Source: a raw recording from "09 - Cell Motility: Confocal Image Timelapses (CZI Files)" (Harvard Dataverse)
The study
Live cells in hydrogels (3D culture inferred) were imaged hourly in four sessions under three conditions: Control, Stiff and CondMed (inferred: untreated, gel stiffening, conditioned medium). Each has three gels and three fields per gel. Species, cell type and gel composition are not stated.

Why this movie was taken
It is one recording of many, made for cell tracking; this is Stiff, gel 2, field 2, first session. Confocal, 10x/0.30. Both panels show the same 639 µm field at 1.07 µm/pixel. Left, grey: constitutive red reporter, maximum projection of 27 planes (nominal step 5.67 µm). Right: the same signal in red over brightfield (middle plane only), used by the authors to track gel drift. 11 frames, 1 h apart, labelled hours 2-12; what hour 0 marks, and treatment timing and dose, are unknown. Fluorescence is lightly smoothed, gamma 0.65, brightest parts saturated, contrast fixed within the movie. Drift is uncorrected: motion shared by the whole field is gel or stage drift, and cells can brighten or fade by entering or leaving the imaged depth. Projection hides movement in depth. Brightfield also shows objects outside that depth, so absence of red does not mean absence of reporter. Large round outlines are unidentified.

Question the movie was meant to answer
Do individual labelled cells move or change shape over these hours, beyond any shared drift, and if so how?

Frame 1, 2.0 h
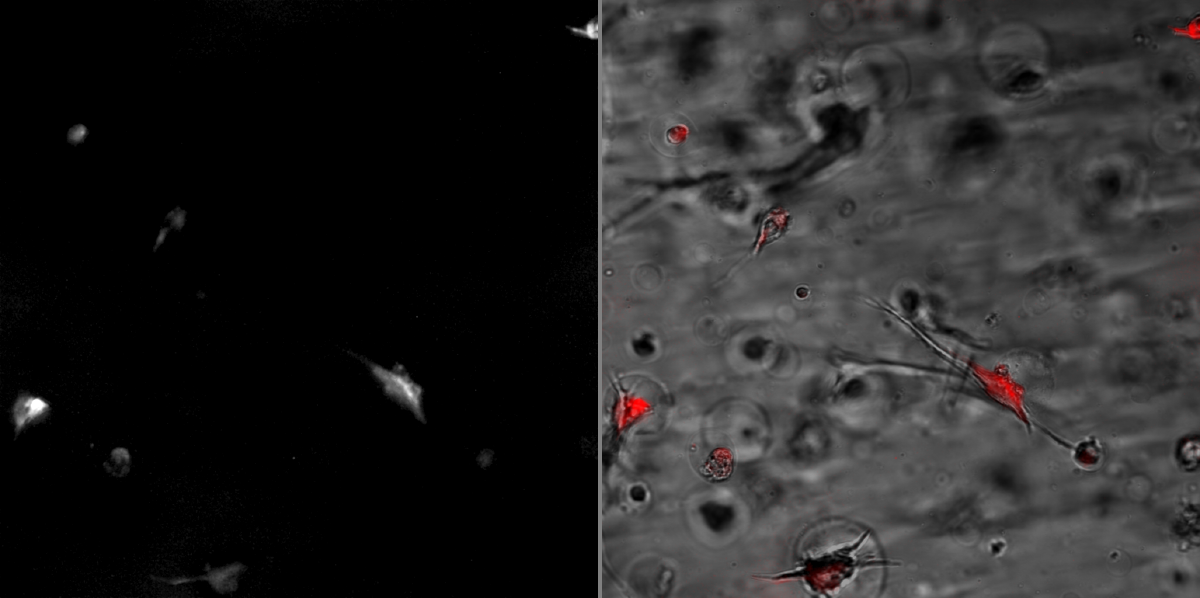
The system is a sparse population of single cells, apparently embedded in a hydrogel and carrying a constitutive red reporter, so the label shows where the cell body is rather than what the cell is doing. In other 3D cultures, mesenchymal-type cells advance by pushing out actin-driven protrusions, gripping the matrix through integrins and pulling with actomyosin, often cutting a path with proteases. A stiffer gel gives firmer grip, but a denser network can also confine the cell. This recording asks which effect shows up as movement or shape change; whether stiffening has already occurred is unknown.

At 2 h the cells are in mixed states. The central labelled cell is already elongated and polarised, with long processes extending beyond its bright body; the reporter is probably faint there because thin processes hold little cytoplasm. One process reaches a small rounded, weakly labelled cell, though contact is unproven. A teardrop-shaped cell trails a single fine extension, and the cell at the lower edge puts out several spikes. Other labelled cells remain round, one of them granular, and could be unspread, confined or dying. Some cells have therefore already deformed or opened space in the gel, but one frame cannot show whether any are migrating.

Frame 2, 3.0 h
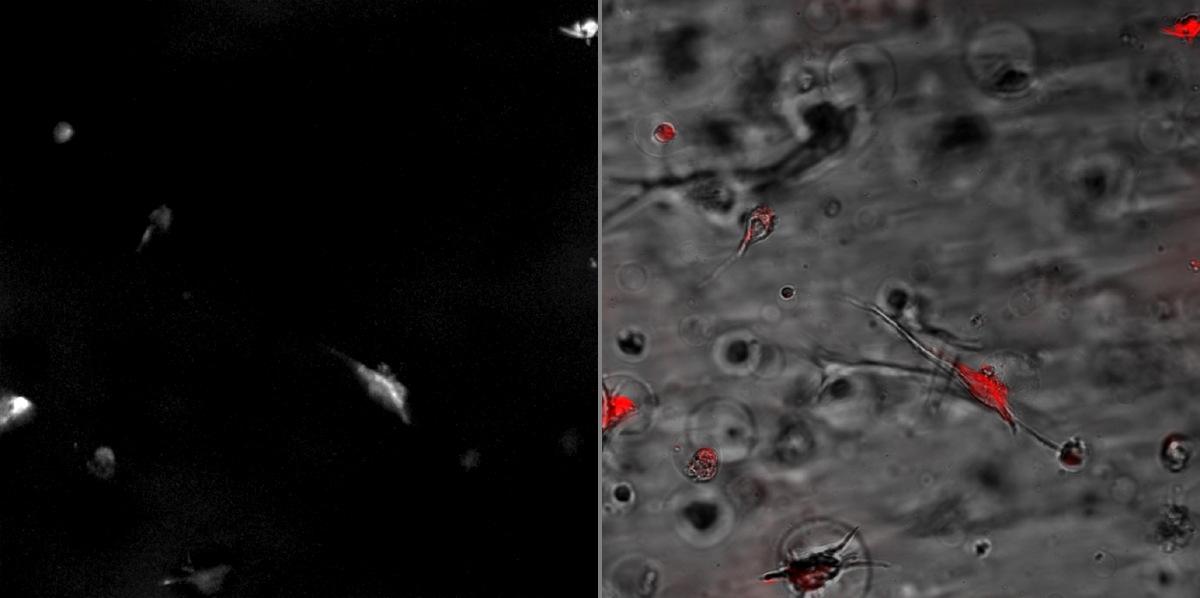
The gel shifts as a block this hour, by about 15 µm, and carries its cells with it: the central cell, the teardrop cell, the round cells and unlabelled particles all move the same way by about the same amount. This is not migration. Within that shared shift, the central cell keeps its body and long processes in the same arrangement, and the teardrop cell keeps its tail, so their protrusions look stable, probably anchored or held in the matrix.

The cell at the lower edge is the likely exception. Its longest labelled spike has apparently shortened by some 20 µm relative to the body, while the body simply rides the drift. Actomyosin-driven withdrawal after adhesions released would fit, though one hour-long step cannot exclude the thin tip fading or tilting in depth. If real, this is protrusion turnover without net travel. The round cells show no spreading.

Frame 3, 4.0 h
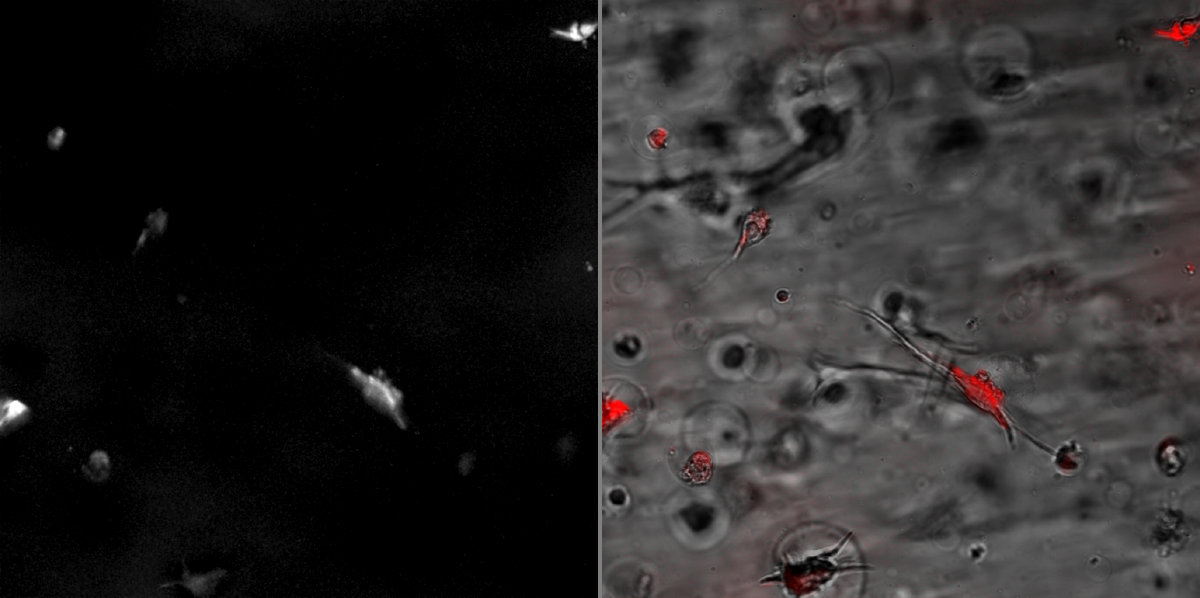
The central cell pushes out a short spur at its front end this hour, beside the arm that reaches the small rounded cell. The spur lengthens by 6-12 µm, the larger figure including a faint rounded tip, while the cell's body stays put relative to the gel. Actin-driven probing would fit, though in one brightfield plane the spur could also have tilted into focus. The two long rearward processes and the arm to the rounded cell keep their arrangement. Holding such long arms for two hours suggests that they are adhered or held in channels in the gel, with little net imbalance of pull to move the body.

The gel keeps drifting but more slowly, about 6 µm this hour, and the cells still ride with it. Unlabelled particles, the teardrop cell's body and its tail tip all make the same small move, so this cell neither travels nor pulls in its tail.

The lower-edge cell changes too. A thin process opposite its labelled spike looks roughly 10 µm shorter, while the body stays in place. Together with the earlier apparent shortening, this would fit actomyosin withdrawing weakly held protrusions, but this process too is judged in one plane. The round cells still show no spreading.

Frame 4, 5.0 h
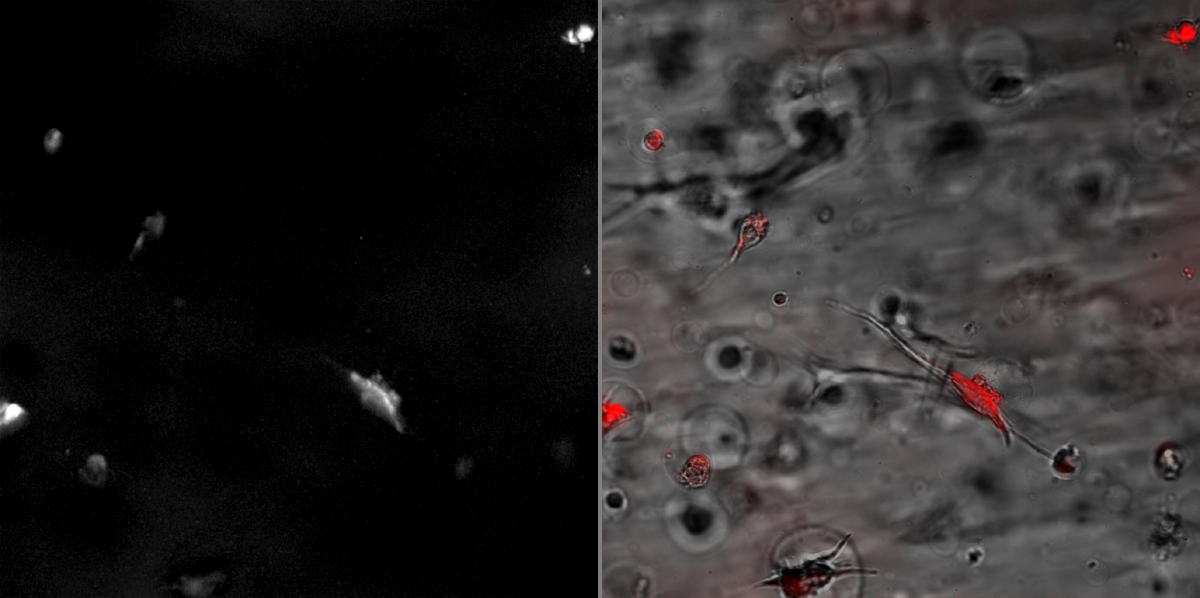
The brightest cell, at the upper corner of the field, makes the clearest shape change so far: it pulls in its pointed inward arm by roughly 13 µm while its rounded lobe swells. The label lost from the arm side is roughly matched by label gained in the lobe, so the arm's contents probably flowed back into the cell body; tilting alone would not swell the lobe. Loss of adhesion followed by actomyosin contraction would fit, but so would rounding before division or early death, and one step cannot separate them. Saturation makes the exchange approximate and hides internal detail. The gel drifts only about 4 µm this hour, too little to explain the change.

The central cell's body still rides the drift. The far end of its longest process comes into sharper focus, so any gain in length there is uncertain, and its front spur has lost the faint tip. At the lower-edge cell, a fine labelled upward spike is no longer distinct, while the thin opposite process regains about 5 µm. That weakens the earlier idea of steady withdrawal: protrusions may be turning over, or tilting through focus.

Below the granular round cell, an apparently unlabelled dark body in a pale halo draws in its corners and becomes rounder without moving. It could be a live cell outside the imaged depth. The teardrop cell and its tail hold their shape.

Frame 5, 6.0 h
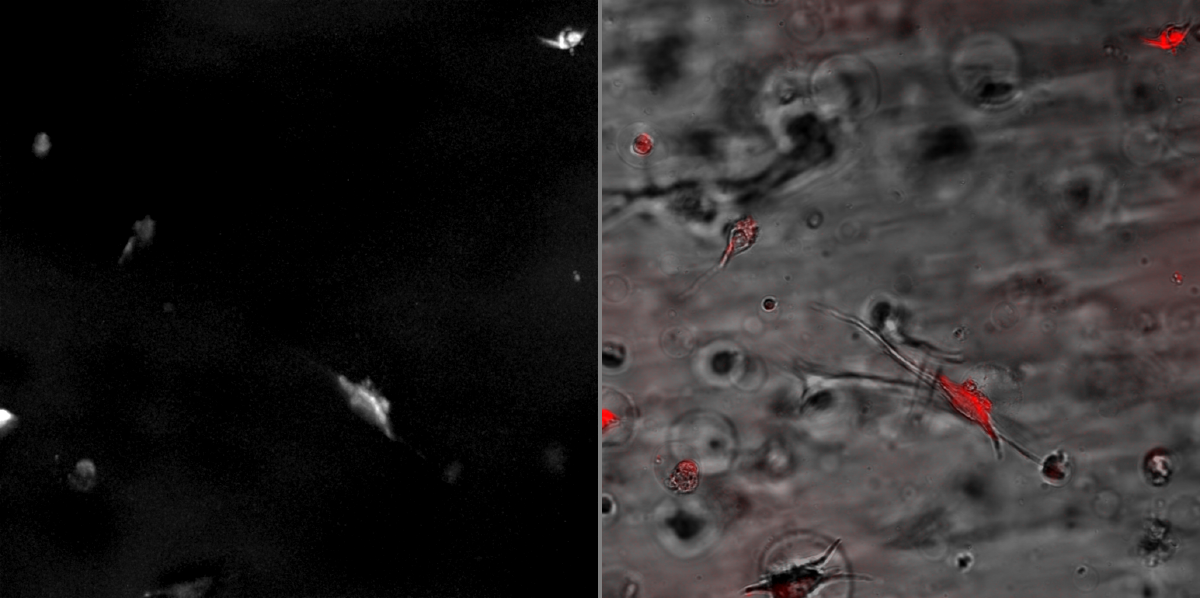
The brightest cell, near the upper corner, reverses last hour's change: its swollen lobe shrinks again as it sends out the pointed arm toward the field's interior, roughly 12 µm beyond where drift would carry its tip, with a thin upper strand beside it. Label returns to the arm side as it leaves the lobe. New actin-driven extension filled by the cell's contents would fit, and it weakens the earlier ideas of rounding for division or early death. This looks more like cycles of withdrawal and re-extension, with little travel of the body.

The gel shifts about 12-13 µm, carrying particles and the teardrop cell with its tail unchanged. Against that drift, the central cell's body stays put, while the end of its longest process reaches about 7 µm farther, a first fairly clear sign of slow tip growth. Its front spur also regains its rounded tip, about 8 µm out. The lower-edge cell's labelled side process gathers a bright bead near its tip but does not clearly lengthen. The dark body below the granular round cell sends out two blunt arms again from an unmoved centre, so it is probably a live cell changing shape in place.

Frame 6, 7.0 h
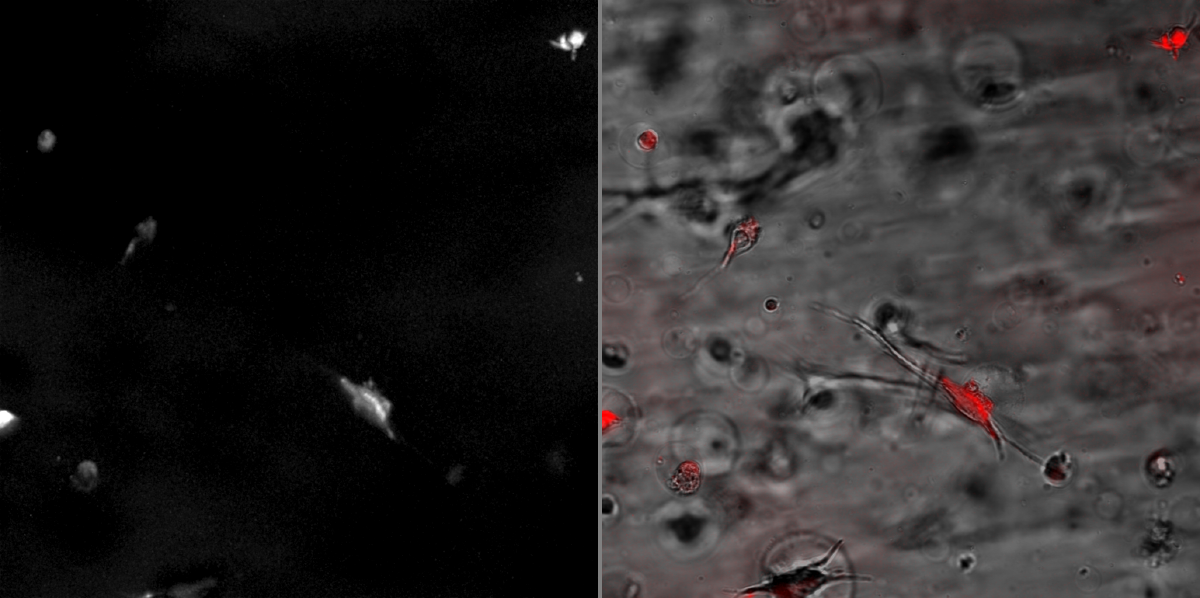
The brightest cell, near the upper corner, withdraws again. Its inward arm ends roughly 8 µm short of where drift would place it, while the lobe of its body swells with returning label, as in its previous withdrawal. This out-and-back cycle supports exploratory protrusion: actin pushes an arm out, its grip probably fails, and actomyosin pulls it in without clear body transport.

The lower-edge cell re-extends its labelled side process by about 20-25 µm, back to roughly the length it had at 2 h. A thin tip now runs beyond the bright bead, which has hardly moved, so growth seems to have come from the far end. One hour-long step in one brightfield plane cannot exclude a thin tip tilting back into focus.

The gel drifts only 2-3 µm, so other changes are easy to judge. The round cell at upper left becomes less oval and shifts about 5 µm beyond the drift, perhaps contracting or rolling within a pocket. An out-of-focus dark body below the teardrop cell moves about 14 µm against nearby particles, toward one side of the pale halo around it; it could be a motile cell, but its identity is unknown. The central and teardrop cells keep their bodies in place; any gain at the central cell's long tip is now only about 3 µm, near measurement error.

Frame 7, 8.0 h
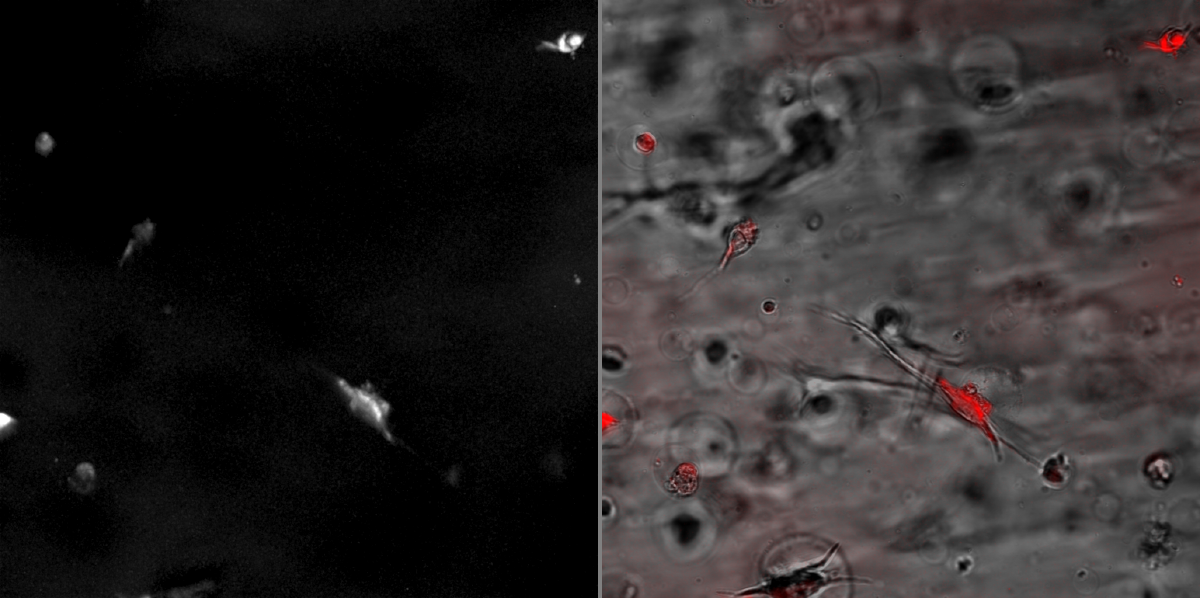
The brightest cell, near the upper corner, pushes its inward arm out again and its lobe shrinks back. The main prong ends about 6 µm beyond where the small shared drift (roughly 3 µm) would place it, and a second, fainter prong forks from it about 6 µm farther. Its body only follows the gel. It has repeatedly extended an arm on roughly the same side, with withdrawals between, which suggests repeated probing along a favoured direction, probably driven by actin polymerisation, without enough lasting grip to haul the body forward.

The lower-edge cell's regrown side process gains only about 4 µm, near measurement error, so its fast re-extension has all but ended.

The dark body below the granular round cell pulls in its two side arms and stretches the other way, again without moving its centre. Nearby particles keep their focus, so a general focus shift is an unlikely cause.

Other cells hold still. The central cell's long tip no longer gains measurably, so its growth has paused or was never well above error. The teardrop cell keeps its tail, and the upper-left round cell just drifts, as does the dark body below the teardrop cell to within a few micrometres. Last hour's shifts in those two are therefore not evidence of sustained migration.

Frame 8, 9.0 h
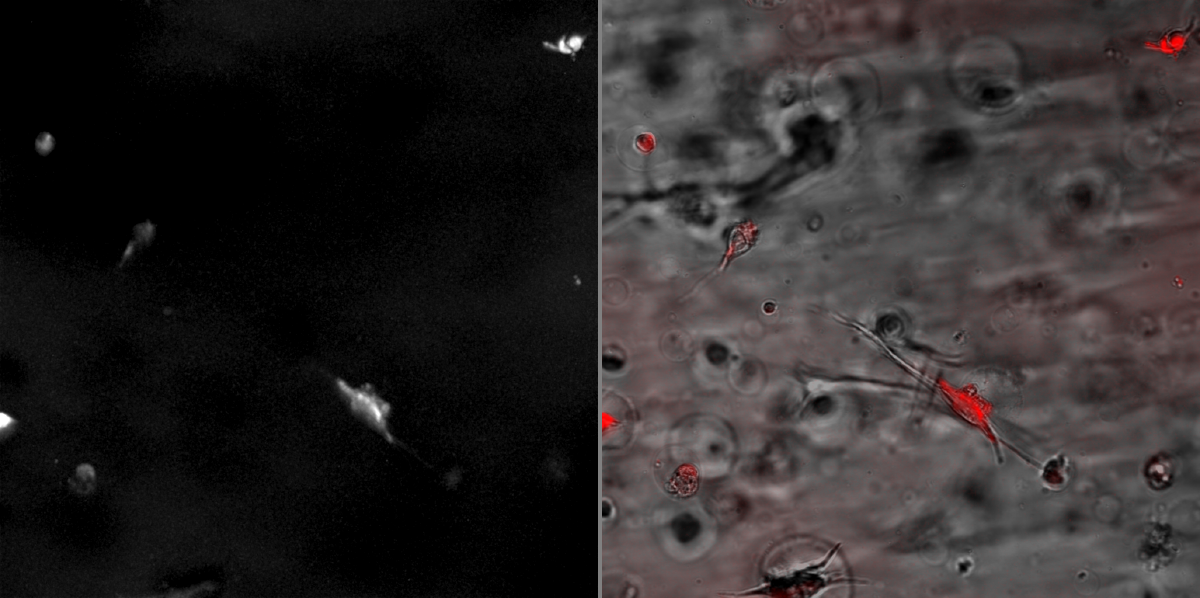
The labelled cells mostly hold position this hour, and with the gel drifting only 1-2 µm this is a fair test of migration. The central cell keeps its body and long tip in place, and the teardrop cell keeps its tail. The brightest cell, near the upper corner, loses the faint second prong at the end of its inward arm but keeps the main one. The arm has not been fully withdrawn this time, so its grip may be lasting longer, but the body is not pulled along.

The clearest change is in an apparently unlabelled rounded body beside the central cell's long process. Its dark core and bright crescent become a more even ring, centred about 5 µm away, while nearby particles keep their focus. Local rounding or movement in depth would fit, but this is one brightfield plane. The dark body below the granular round cell also rounds up, from a tapered shape, without moving.

The lower-edge cell's side process keeps its new length, so it too now holds an extended arm without moving its body.

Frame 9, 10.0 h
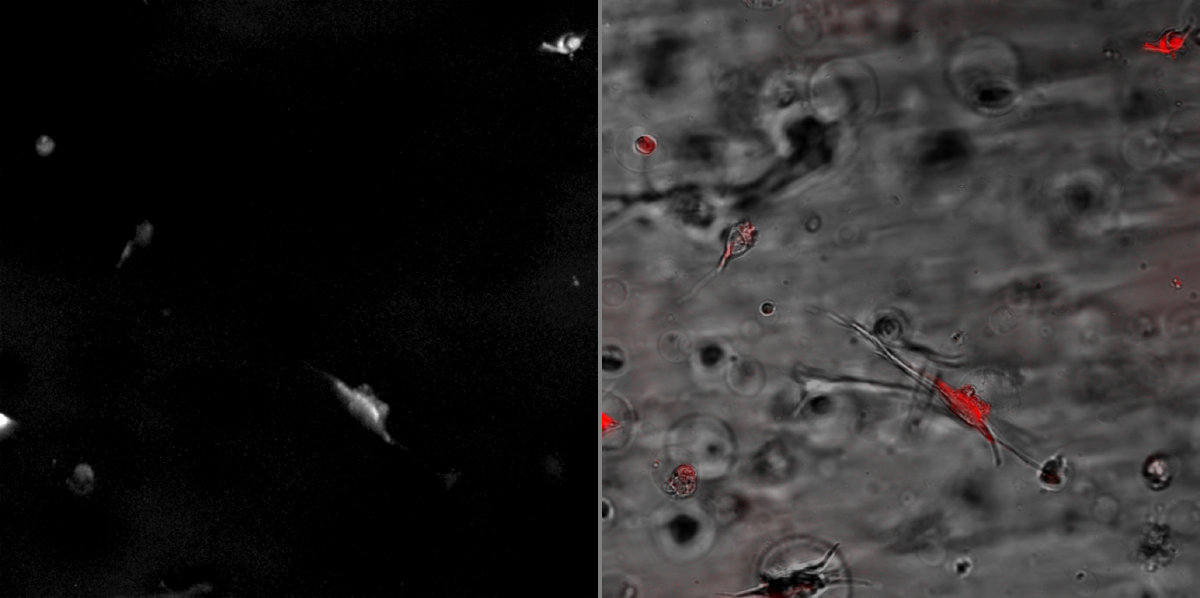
The labelled cells again stay where they are: the gel drifts only about 2-3 µm, and the central and teardrop cells' bodies go with it. The brightest cell, near the upper corner, keeps its inward arm for a second hour without pulling its body after it. An arm that was withdrawn in an earlier cycle now persists, so its adhesions are probably holding better, but the pull is not enough to move the body through the gel.

The reporter signal dips in several cells at once: the central, teardrop and upper-left round cells all dim, together with the background haze. The central cell's label therefore fades in the arm that reaches the small rounded cell, and the teardrop cell's labelled body looks narrower, mainly because the whole field is dimmer. Neither cell need have moved cytoplasm or contracted, and brightfield shows the central cell's arms and the teardrop cell's tail in place. The upper-left round cell becomes slightly rounder and does not spread.

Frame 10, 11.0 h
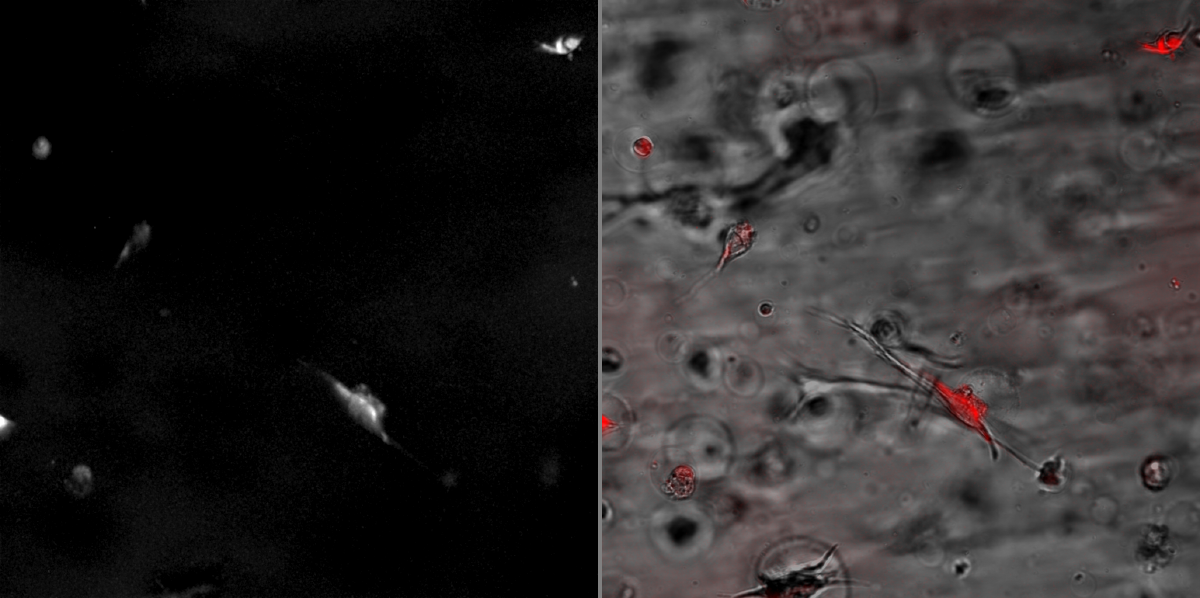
The out-of-focus dark body below the teardrop cell moves again. It shifts about 13 µm relative to the gel and becomes less round, while the ring and particles beside it only follow the 2-3 µm drift. It turns sharply from its jump at 7 h and partly reverses that move, so this is intermittent repositioning, perhaps within a pocket, rather than steady advance. Its identity is still unknown, and it has no clear label.

The central cell begins to draw in its front spur, which ends about 8 µm short of its position an hour ago and looks thicker. Actomyosin-driven withdrawal would fit, though a tilt in depth could contribute. Its label is visible again in the arm reaching the small rounded cell as the other cells also brighten, which supports a field-wide change in signal rather than a cytoplasmic shift. Its body stays in place.

The brightest cell, near the upper corner, keeps its inward arm for a third hour, with a thin spike still standing on the opposite side. Grip at both ends could balance and leave the body where it is. The teardrop cell holds still.

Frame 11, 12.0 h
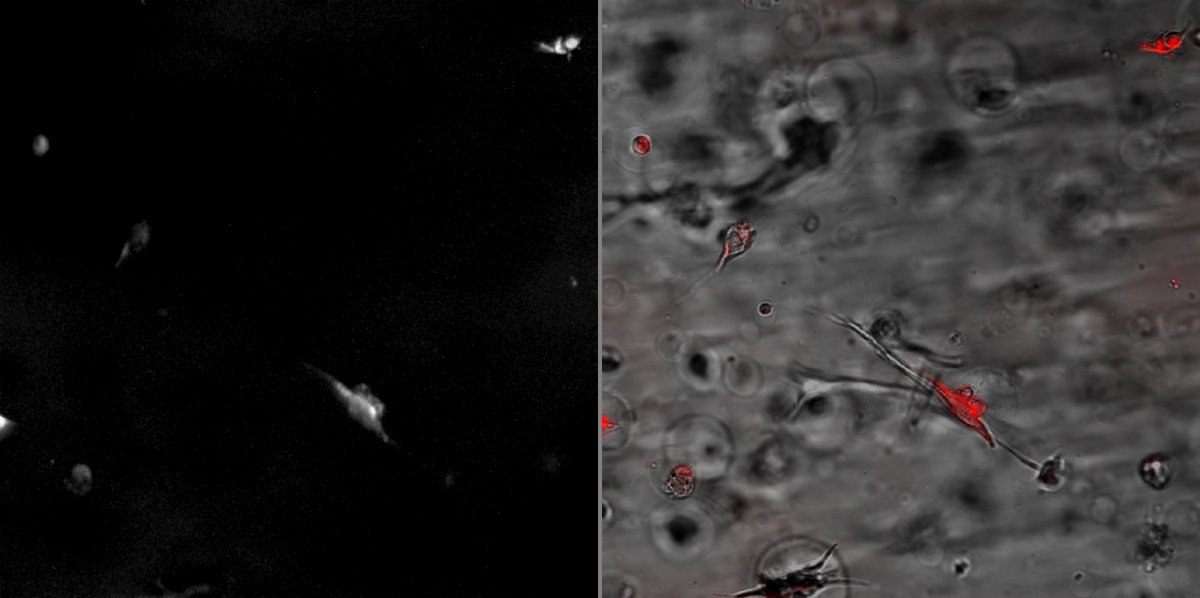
Protrusion changes without body transport continue in the final hour. With the gel almost still (under 1 µm), the central cell draws in its front spur by a further 13 µm or so, leaving a stub, while its body and main arms stay in place. Shortening for a second hour makes active local withdrawal more likely than a single tilt out of focus, though both remain possible. The end of the arm beside the small rounded cell looks thicker than before, as if material had gathered there.

The brightest cell, near the upper corner, keeps its inward arm for a fourth hour while its body stays lobed, so the grip probably persists but still does not pull the body along.

An apparently unlabelled, granular body above the teardrop cell changes outline too, spreading toward the neighbouring dark strand. It could be a deforming cell, but it is blurred. The dark body below the teardrop cell stays within about 3 µm of its new position, which fits a move followed by a pause.

Over these ten hours, labelled cells remodel their arms or hold still; none clearly migrates. One Stiff field alone cannot attribute this to stiffness.

